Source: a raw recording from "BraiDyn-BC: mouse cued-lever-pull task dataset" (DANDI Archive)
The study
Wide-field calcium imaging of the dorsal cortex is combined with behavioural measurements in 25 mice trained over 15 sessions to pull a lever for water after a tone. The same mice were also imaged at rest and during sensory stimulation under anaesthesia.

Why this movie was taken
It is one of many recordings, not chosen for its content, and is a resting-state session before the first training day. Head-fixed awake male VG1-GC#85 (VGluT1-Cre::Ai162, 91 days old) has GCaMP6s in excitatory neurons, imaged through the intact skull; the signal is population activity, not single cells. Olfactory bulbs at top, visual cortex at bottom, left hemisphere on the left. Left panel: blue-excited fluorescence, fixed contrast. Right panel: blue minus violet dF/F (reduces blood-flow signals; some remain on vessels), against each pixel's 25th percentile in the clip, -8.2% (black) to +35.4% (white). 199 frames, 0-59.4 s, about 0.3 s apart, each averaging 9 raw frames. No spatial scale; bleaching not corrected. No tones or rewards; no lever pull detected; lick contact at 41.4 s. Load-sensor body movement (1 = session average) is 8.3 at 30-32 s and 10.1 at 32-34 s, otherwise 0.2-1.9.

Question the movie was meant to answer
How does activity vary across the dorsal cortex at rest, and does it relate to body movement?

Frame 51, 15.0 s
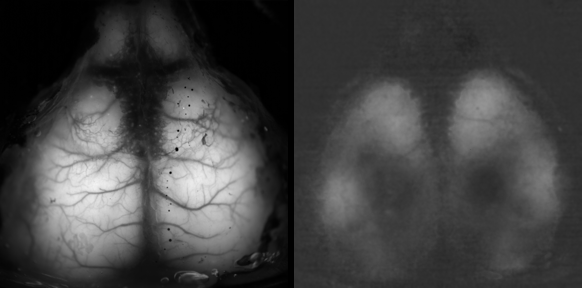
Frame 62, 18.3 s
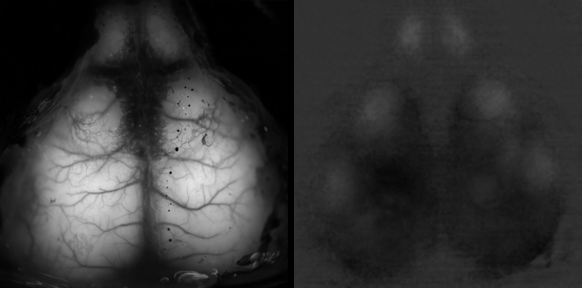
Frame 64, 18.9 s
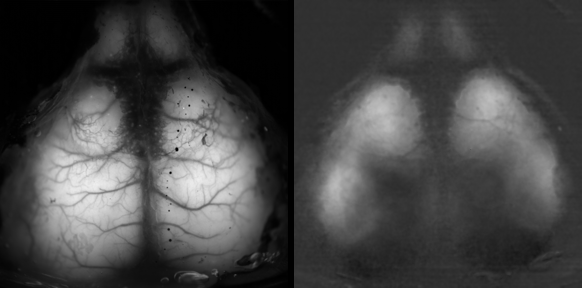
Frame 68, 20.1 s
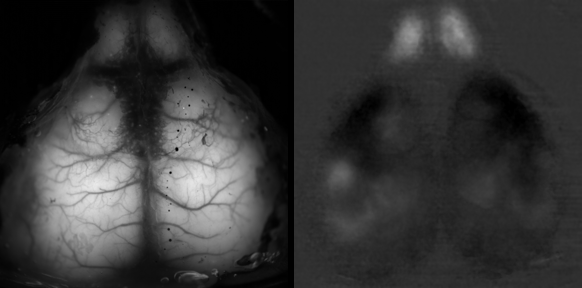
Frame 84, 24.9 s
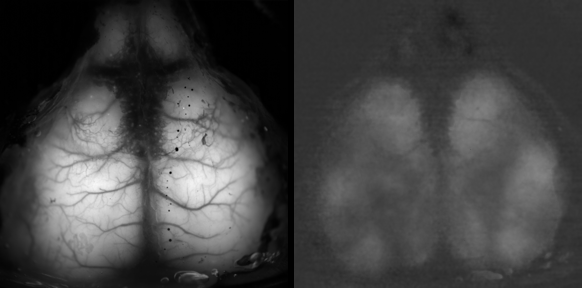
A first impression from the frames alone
Parietal modules strongly active during movement are left out of frontal-lateral bursts. Seen: both patches stand out as bright discs around the movement bout (29.7-34.2 s). They are dark holes inside otherwise raised cortex at 15.0, 40.5, 44.1 and 59.4 s, and stay weak at 18.9 s. The same compact domain thus appears with both signs, while its neighbours join the burst. Exclusion occurs before and after the bout, so it is not just after-depression. Inference: limb/trunk cortex may be gated out of bursts driven through orofacial or whisker circuits, by local inhibition or absent body feedback. Residual blood signal is less likely because the shape is rounded and does not follow vessels.

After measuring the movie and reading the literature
Movement-linked cortex patches only sometimes miss frontal bursts
In a resting mouse, a pair of cortex patches that light up when the body moves showed as clear dim spots at 3 of 18 bursts of front and side cortex, but their average activity at bursts was not below chance, so they look like a loosely coupled body region and active shut-out is untested.

First, what could not be tested or came out mixed. Area identity, inhibition and body feedback need limb maps, silencing and video, none available. One of my own tests opposes my reading: in the main movie the patches are low relative to posterior and medial cortex at bursts beyond chance (P 0.02; not in blue alone, P 0.20), and blue-only holes at bursts exceed chance in 2 of 6 movies.

What is seen: two mirror-image central patches reach 32-35% during the movement bout and sit near baseline at the five named bursts, while frontal and lateral cortex rises. The holes survive without violet subtraction. A strict hole occurs at 3 of 18 quiet burst peaks (5 of 21 in blue). At 18.9 s posterior cortex is equally low, so no local hole exists. The patches rise by 5-8% in many other bursts.

Does bursting shut them out? Absolute level at bursts is below time-shifted chance in 0 of 6 movies and at or above the shift mean in 6 of 6. Only a fall of about 2.8% in the main movie would have been detected, so weak gating remains possible. Patch activity follows the load sensor in 6 of 6 movies (r 0.58-0.84). The simplest account is a body-linked module loosely coupled to a frontal-lateral network, at about 65%.

The first reader ruled out after-depression because exclusion occurs on both sides of the bout. That is too quick: strict holes at peaks are 0 of 7 before and 3 of 11 after, although hole frames at 13.8-17.7 s do precede it. Across movies, holes cluster after movement in 3 of 6 and the opposite in 3 of 6. My earlier use of the day-1 movie against this rival was wrong, because its burst holes follow an earlier movement.

Could processing produce it? Averaging nine raw frames (0.3 s) and 1-pixel smoothing may merge or hide brief joining, but cannot carve a rounded local hole. The blue check is itself reconstructed from an 8-bit panel, with about 5% of disc pixel-frames clipped, mainly relevant to bright frames. The excerpt is one of ten minutes, so burst counts and rates may not represent the session.

Nearest opened paper: PMC7026117, with separate limb and whisker spontaneous motifs in quiet wakefulness; PMC10986998 ties limb cortex to movement. The source paper passages contain no such analysis. What is left is a modest description in one minute each from four mice, with the selective-sparing question open.

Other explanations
1. Post-movement change (after-depression, or a different burst type after movement), about 15%. For: main movie strict holes at bursts 0/7 before vs 3/11 after; disc minus (posterior, medial) +0.33 before vs -1.20 after; blue agrees. Hole frames within 15 s of movement: main 7/36 vs 6/133 otherwise; other2 7/50 vs 4/135; other5 6/49 vs 8/136. Against: other6 2/57 vs 9/90, other4 1/81 vs 9/104, other3 0/74 vs 13/67, so 3 of 6 for and 3 of 6 against; hole frames at 13.8-17.7 s precede the main bout. The other6 burst holes follow an earlier movement by 8 and 13.5 s, so they do not exclude this rival.
2. Active gating by local inhibition, about 12%. For: the local-contrast and blue hole-count results above. Against: absolute level below chance in 0/6; many bursts joined; local contrast P is 0.09-0.99 in the other five. No inhibition or thalamic recording, so the mechanism is untested.
3. Violet subtraction or blood signal, about 5%. For: the corrected local contrast weakens in blue (P 0.02 to 0.20), and subtraction visibly changes bout values. Against: holes persist, and are more numerous at bursts, in blue.
4. Display, baseline or averaging, about 3%: a fixed 25th-percentile baseline cannot make a hole that comes and goes in a second or two.

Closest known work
Nearest opened: PMC7026117 (passages): spontaneous forelimb, hindlimb and whisker motifs matched to sensory templates, also in quiet wakefulness. Same: body-part cortex has separate spontaneous events. Differs: voltage dye, stress study, no test of a limb area being spared during frontal-lateral bursts.
PMC10986998 (opened, passages): forelimb and hindlimb somatosensory areas contribute most to decoding rest vs locomotion. Same: limb cortex marks movement. Differs: no burst-triggered test.
PMC5328594 (opened, passages): spontaneous motifs in awake and anaesthetised mice with separate hindlimb and barrel seed maps; a barrel neuron's map covers barrel and motor cortex of both hemispheres. Differs: spike-triggered.
PMC11136495 (opened, passages): in an example session, movement/arousal-correlated neurons concentrate in M1 and limb cortex, lower in barrel, nose and mouth cortex. Differs: two-photon.
PMC5174115 (opened, passages): review with a hindlimb-seeded spontaneous correlation map. PMC10120783 (opened, passages): S1 nodes most active in steady walking.
Not openable, leads only: PMC3928052, PMC6608481, PMC6768091.
Left as new: only the description of limb-like patches as occasional holes in frontal-lateral bursts, and an unsettled relative deficit at bursts in 2 of 6 movies.

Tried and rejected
Corrected from the first version: I had said the other6 holes preceded movement and so argued against after-depression; they follow an earlier movement at 2-4 s by 8 and 13.5 s. I had also called the discs the brightest non-visual cortex, which was not mapped; they are the brightest of the neocortical regions measured at 32.1 s. Holes at bursts had not been compared with a time-shift null; now done.
Ring comparison puts the disc low at 14/17 peaks but includes cortex nearer the burst core; kept as evidence, replaced by four neighbours. NMF-peak discs with automatic burst regions: disc rise below ring in 15/24 (main), 13/19, 3/12, 16/21, 1/9, 6/14; disc rise >2% in 13/24, 10/19, 9/12, 18/21, 6/9, 12/14. Hole map: holes concentrate at the discs (8-12% of quiet frames vs median 1.8%), over a small valid area.
Tests that cannot be run here: atlas/limb mapping, video, silencing, raw violet traces, all rest sessions. No correction for multiple tests; about a dozen shift tests were made.

